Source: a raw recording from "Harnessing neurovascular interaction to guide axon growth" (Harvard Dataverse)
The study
The authors grow human brain endothelial cells (hCMEC/D3) with human brain vascular pericytes in a collagen/hyaluronan gel inside a microfluidic device, where they can form microvessels, and study these vessels and their relation to axons. No neurons or axons are described in this assay.

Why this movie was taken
It is one of several stage positions filmed to develop a barrier test, in which 4-kDa FITC-dextran is perfused through the gel, outside the vessels. The cells and dye are inferred from the paper. Grey is 488 nm fluorescence, combining pericyte GFP (bright cells) and dextran (diffuse); endothelial cells are unlabelled. Dye-excluding cells or lumens would look dark, but a field need not contain a lumen. Culture age, flow or static culture, pump rate and perfusion onset are unknown; no thrombin is mentioned for this file. Single confocal plane, 1.24 µm/pixel (field about 635 µm), 95 frames, 6.4 s apart, 0 to 10.0 min from frame 1. Contrast is fixed, gamma 0.7; frames are not registered, so gel or focus drift could move cells or take them out of the plane.

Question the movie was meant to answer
How does the diffuse signal change over time across the gel, and does it differ inside any dark, dye-excluding regions?

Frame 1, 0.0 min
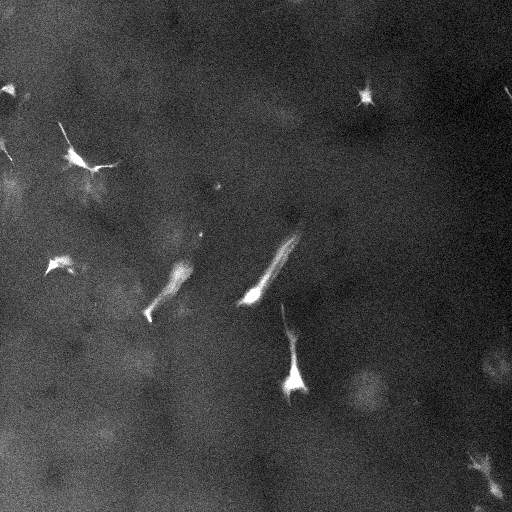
The pericytes are spread and anchored in the collagen/hyaluronan gel: GFP fills compact bodies with tapering processes, some star-shaped, others stretched to roughly 100 µm, as expected of live mesenchymal cells pulling on a fibrous matrix. They lie mostly apart and do not outline a vessel network. One long cell near the centre has two bright edges flanking a dimmer core, so it might sheathe a thin tube, but paired processes or a flattened cell would look similar. The endothelial cells carry no label, so their arrangement cannot be read directly.

In brain capillaries, tight junctions and scarce transcytosis limit paracellular leak, and pericytes help maintain that barrier. The assay challenges it from outside. Four-kDa dextran, only a few nanometres across, should pass easily through the gel's much larger pores, while a sealed endothelium should delay its entry into a lumen.

The gel signal is low but already strongly graded: the left edge carries roughly three to four times the signal of the right edge, and the lower gel is brighter than the upper. Dextran has probably begun to enter before filming. Two neighbouring fields of the same assay are graded in other directions, which argues against a fixed illumination pattern; out-of-focus pericytes probably make the soft round patches. A small dark hollow beneath the cell at the upper left edge and a vague shadow below the star-shaped cell are candidates for dye exclusion; neither is a demonstrated lumen.

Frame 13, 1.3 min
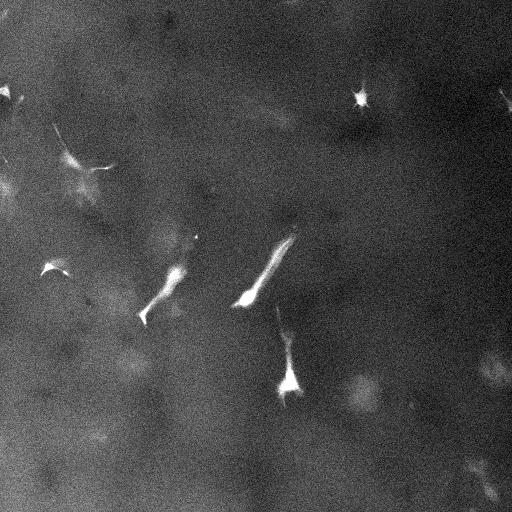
Dextran is probably accumulating throughout the gel. The diffuse signal climbs by 20–25% from the left edge to the right edge, so the dim right side gains as large a fraction as the bright left. In absolute terms the left gains most, which steepens the gradient. A static lamp pattern would not brighten, so dye is the likeliest source. In solution 4-kDa FITC-dextran diffuses at about 135 µm²/s, only slightly slower in collagen gel (PMC3842966), enough to carry it roughly 100–150 µm in 80 seconds. The far side therefore probably held some dye already, or receives it from other planes or by slow flow.

The pericytes shift together by about 6–7 µm, mostly leftward, while some blur and others sharpen. This is gel or stage drift with a focus change, not migration; the lower-right cell's fading therefore does not show GFP loss. The long central cell's paired edges have partly merged, which weakens the sheath reading.

Small dark spots in the brightening left gel could be unlabelled endothelial cells excluding dye. The shadow below the star-shaped cell persists but itself brightens by about a fifth, as its surroundings do, so neither tests a barrier yet.

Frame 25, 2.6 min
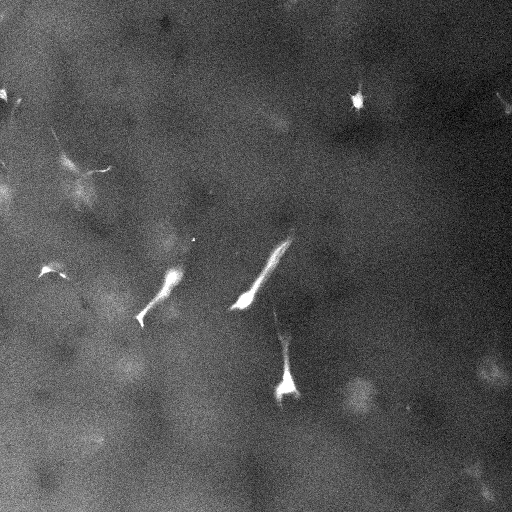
Dextran probably keeps building up across the whole field. The diffuse signal rises by another 16–24%: the left still gains most in absolute terms, but the right now gains the larger fraction. The rise is gradual and no sharp front crosses the gel, which fits a small molecule spreading through open pores, though slow perfusion flow or supply from above and below the plane could look the same.

The dark spot near the top and the shadow below the star-shaped cell move with the pericytes, by about 5 µm left and downward. They therefore belong to the sample rather than to the illumination. The shadow brightens in step with the gel around it and stays at about half its signal. A dye-excluding structure seen through out-of-focus dye would do this, but the shadow has no clear wall and could equally be an unlabelled cell or an out-of-focus object.

The pericytes keep their overall shapes. The star-shaped cell's lower processes fade as other cells also blur, so continued focus drift explains this better than retraction.

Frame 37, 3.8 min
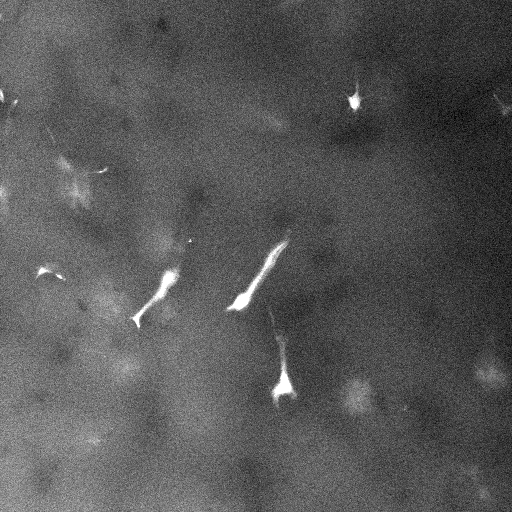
Dextran probably keeps filling the gel, and the far side is catching up. The diffuse signal rises by about 11% at the left edge, 16% around the central pericytes and 21% at the right edge, although that edge is still the darkest. Slowing gain on the left with steady gain on the right is what spread away from a left-hand source would give. Free diffusion would carry a 4-kDa dextran roughly 250 µm in nearly four minutes, less than half this field, so a lasting gradient needs no barrier, though slow flow could also contribute.

A dark patch beside the upper end of the long central pericyte, barely separable at the start, is now about a quarter darker than the gel to its right, because it brightens less than that gel does. That favours an object excluding dye, probably an unlabelled endothelial cell or cluster, although focus drift could also reveal it. The shadow below the star-shaped cell brightens in proportion to its surroundings. About 60 µm long, it is large for one cell but has no visible wall, so a lumen remains unproven.

The pericytes drift together about 4 µm further left. The branched cell at upper left loses its middle while its process tip stays visible, which fits continued focus drift better than retraction.

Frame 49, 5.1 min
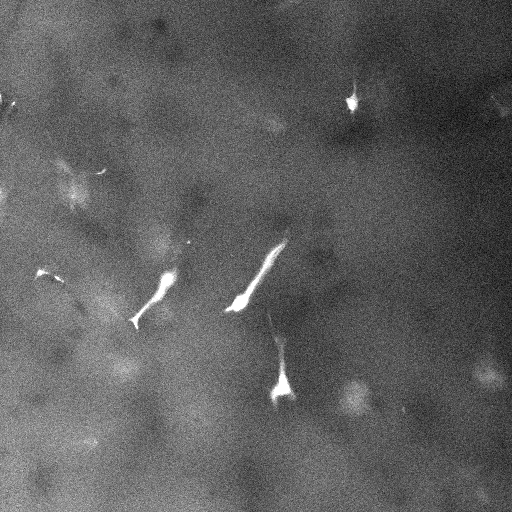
Dextran continues to accumulate, probably at a slowing pace on the left. The diffuse signal rises by about 8% at the left edge, 13% near the central pericytes and 18% at the far right, which is still darkest. The gel therefore keeps a left-to-right gradient halfway through the movie, but the right edge has climbed from about a quarter to over a third of the left edge's signal, with no sharp front.

The shadow below the star-shaped pericyte still holds about half the signal of the gel below it, although its own signal has roughly doubled since the start. Dextran of this size could diffuse across 60 µm of open gel in well under a minute, so slow diffusion alone is unlikely to sustain this deficit for minutes. Something probably excludes dye or shades the plane there: a cell cluster, a lumen or an out-of-focus object. The proportional brightening could come from dye above and below it. Short dark streaks at left could be elongated unlabelled endothelial cells, but none forms a traceable tube.

The pericytes move together by about 3 µm, left and slightly downward. The star-shaped cell looks more compact and the right-edge cell fainter, probably from continued focus drift; neither demonstrates contraction.

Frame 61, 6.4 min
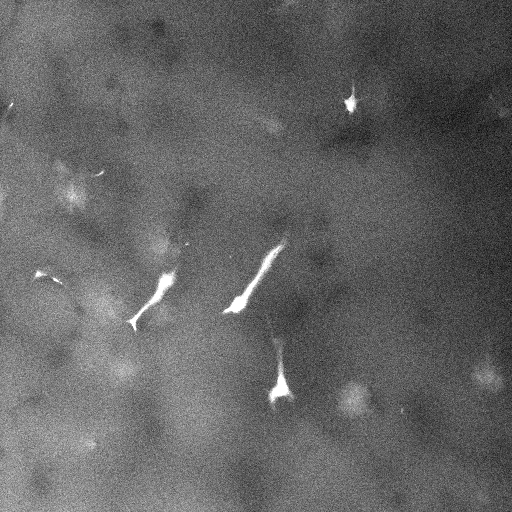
Dextran probably keeps spreading rightward, and the relative gradient in the gel is easing. The diffuse signal gains about 6% at the left edge, 11% in the middle and 15% at the far right, so the dim side now adds nearly as much signal as the bright side. The absolute left-to-right difference has almost stopped growing. Small, steady increments with no front fit spread from a source whose near side is levelling off, though slow perfusion is not excluded.

The dark patches beside the long central pericyte and above the lower one brighten slightly less than the gel around them and so stand out a little more, while the shadow below the star-shaped cell brightens in proportion. Dye exclusion by unlabelled endothelial cells is the likeliest reading of the patches. The lower pericyte's fine upper process reaches toward one of them, which could mean pericyte–endothelial contact, but a single plane cannot show this. None of the patches joins into a tube, so endothelial barrier function remains untested here.

The pericytes keep their shapes and drift together about 3 µm left and slightly downward, with no sign of independent migration.

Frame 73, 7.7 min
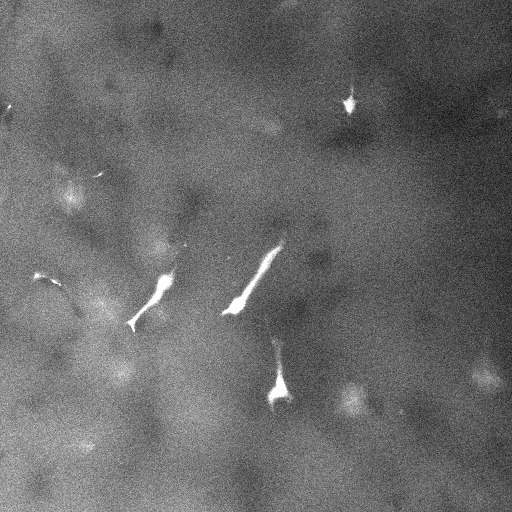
Dextran still accumulates across the gel, more slowly than before. The diffuse signal gains about 5% at the left edge, 8% in the middle and 12% at the far right, which remains darkest. The dye has therefore not equilibrated across the field after nearly eight minutes, but the right edge now holds about two-fifths of the left edge's signal. This step does not separate slow diffusion from weak flow.

The patches around the central cells stay darker than their surroundings, and the shadow below the star-shaped pericyte stays at half the signal of nearby gel while brightening with it. With no change in that ratio, there is no sign of preferential filling. A dark body beside the process at the upper left edge grows more distinct, while the one beyond the end of the curved pericyte at left loses contrast, as expected when focus drift brings one object into the plane and takes another out. Both are probably unlabelled endothelial cells excluding dye. Their position next to pericytes could reflect contact, but neither belongs to a traceable tube, so there is still no lumen to test.

The pericytes drift together by only 2–3 µm, left and downward. The lower cell's fine upper process continues to fade, more likely leaving focus than retracting.

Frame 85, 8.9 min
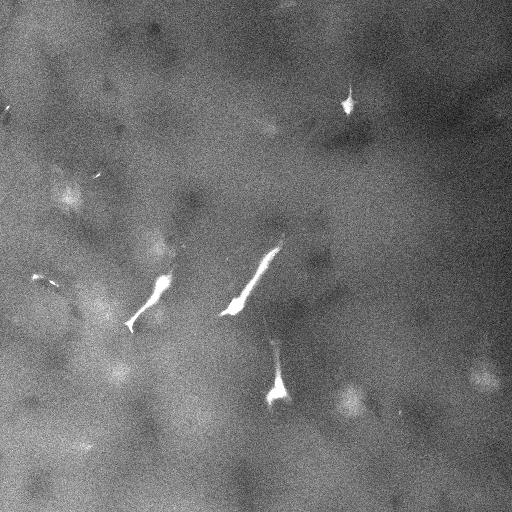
Dextran probably continues to spread rightward in small steps: the diffuse signal gains about 3% at the left edge and 10% at the far right, so in absolute terms the dim side now gains slightly more. The far right edge stays darkest. Over nearly nine minutes, free diffusion would carry a 4-kDa dextran roughly 350 µm, just over half this field, so an unfinished gradient is still expected if dye enters from the left. The illumination profile is unknown, so this signal cannot be read directly as concentration.

The patches around the central cells remain darker than the gel, and the shadow below the star-shaped pericyte keeps about half the signal of nearby gel, brightening with it rather than filling preferentially. Persistent exclusion by unlabelled cells still fits best, but without a visible wall or lumen it does not measure endothelial permeability.

The lower pericyte's fine upper process shows faintly in this one frame, although it is barely detectable in those around it. This brief flicker is not regrowth; the process is still there, probably just outside the plane. The pericytes drift together only about 2 µm left, without independent migration.

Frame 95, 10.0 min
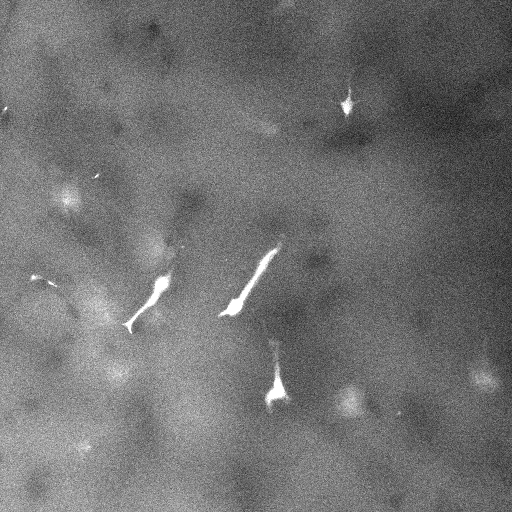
Dextran is still accumulating in this last, slightly shorter interval: the diffuse signal gains about 3% at the left edge, 5% in the middle and 7% at the far right. The far right edge stays darkest, so the dye has not equilibrated by ten minutes. Over the whole movie the signal roughly doubles at the left edge and more than triples at the right. This front-free rise, levelling off first on the left, fits spread from that side, but it does not separate diffusion from weak flow or supply from other planes.

The patches around the central cells stay darker than the gel. The shadow below the star-shaped pericyte has tripled in signal, as has the gel beside it, so it neither fills preferentially nor resists filling measurably. Unlabelled cells excluding dye, veiled by out-of-focus dye, remain the likeliest explanation. Without a walled lumen, this field shows dye spreading through gel but gives no measure of endothelial permeability.

The pericytes keep their shapes and shift together only 1–2 µm left. This shared drift has slowed from about 6–7 µm per interval at the start. Two neighbouring fields of the same assay drift in the same direction at nearly the same rate, so stage or device settling explains it better than local gel relaxation or cell traction.

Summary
Pericytes anchor in a collagen/hyaluronan gel whose open pores should let 4-kDa dextran pass, while cells or a sealed endothelium should exclude it. At 0.0 min the gel signal is low but already three to four times higher at the left edge than at the right. It then rises across the whole field in every interval, by 20–25% in the first 1.3 min and 3–7% in the last, with no front. By 10.0 min it has roughly doubled at the left edge and more than tripled at the right, which is still darkest, at just under half the left edge's signal. The left levels off first, which fits spread from that side by diffusion, weak flow or both. Dark patches beside the central pericytes grow clearer because they brighten less than the gel; they are probably unlabelled cells or clusters excluding dye. A roughly 60 µm shadow below the star-shaped pericyte brightens in step with its surroundings. The pericytes drift together by about 26 µm, left and downward, at a slowing rate. The branched upper-left cell and the lower-right cell fade from the plane, probably through focus drift. No independent migration or vessel assembly is evident.

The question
The movie answers this partly. The diffuse signal rises throughout the gel from 0.0 to 10.0 min. The left-to-right gradient eases in relative terms (right edge about 27% of the left at first, 46% at the end) but persists. The dark regions stay darker than their surroundings, but they also brighten: the shadow below the star-shaped pericyte triples, holding about half the signal of the gel below it throughout, whereas a patch beside the long central pericyte only doubles and falls from parity to about two-thirds of the gel to its right. The patch suggests exclusion, with focus drift a possible contributor; the shadow shows neither exclusion building up nor preferential filling, since out-of-plane dye could veil it. Whole cells would exclude dextran just as a sealed lumen would, and no patch has a visible wall or forms a traceable tube. Endothelial permeability is therefore not measured. Neighbouring fields have gradients in other directions, so fixed illumination probably does not cause this one, but the illumination profile and perfusion onset remain unknown and prevent reading absolute concentration.

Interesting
The central long pericyte shows paired edges around a dim core at 0.0 min but looks nearly solid by 5.1 min. As focus drifts, the plane could be passing from the middle of a sheath to its wall; a flattened cell remains as plausible. My confidence is low. A z-stack with an endothelial stain would decide.

The shadow below the star-shaped pericyte keeps its place beside that cell, and a dark body lies beyond the curved left pericyte's tip (clearest from 1.3 to 5.1 min). Pericytes may contact endothelial cells or clusters there. I am fairly confident that these objects belong to the sample, but not that they touch. CD31 or VE-cadherin staining with high-resolution 3D imaging would test this.

The middle of the field brightens almost in step with its edges. If illumination were even, diffusion within this plane from the field's edges, at the rate known for this dextran in solution (PMC3842966), would lag behind that rise, so dye may also arrive from above and below or by flow; a brighter-lit centre could hide the difference. My confidence is low. A dye-filled blank gel to map illumination, and a z-stack during perfusion, would settle it.

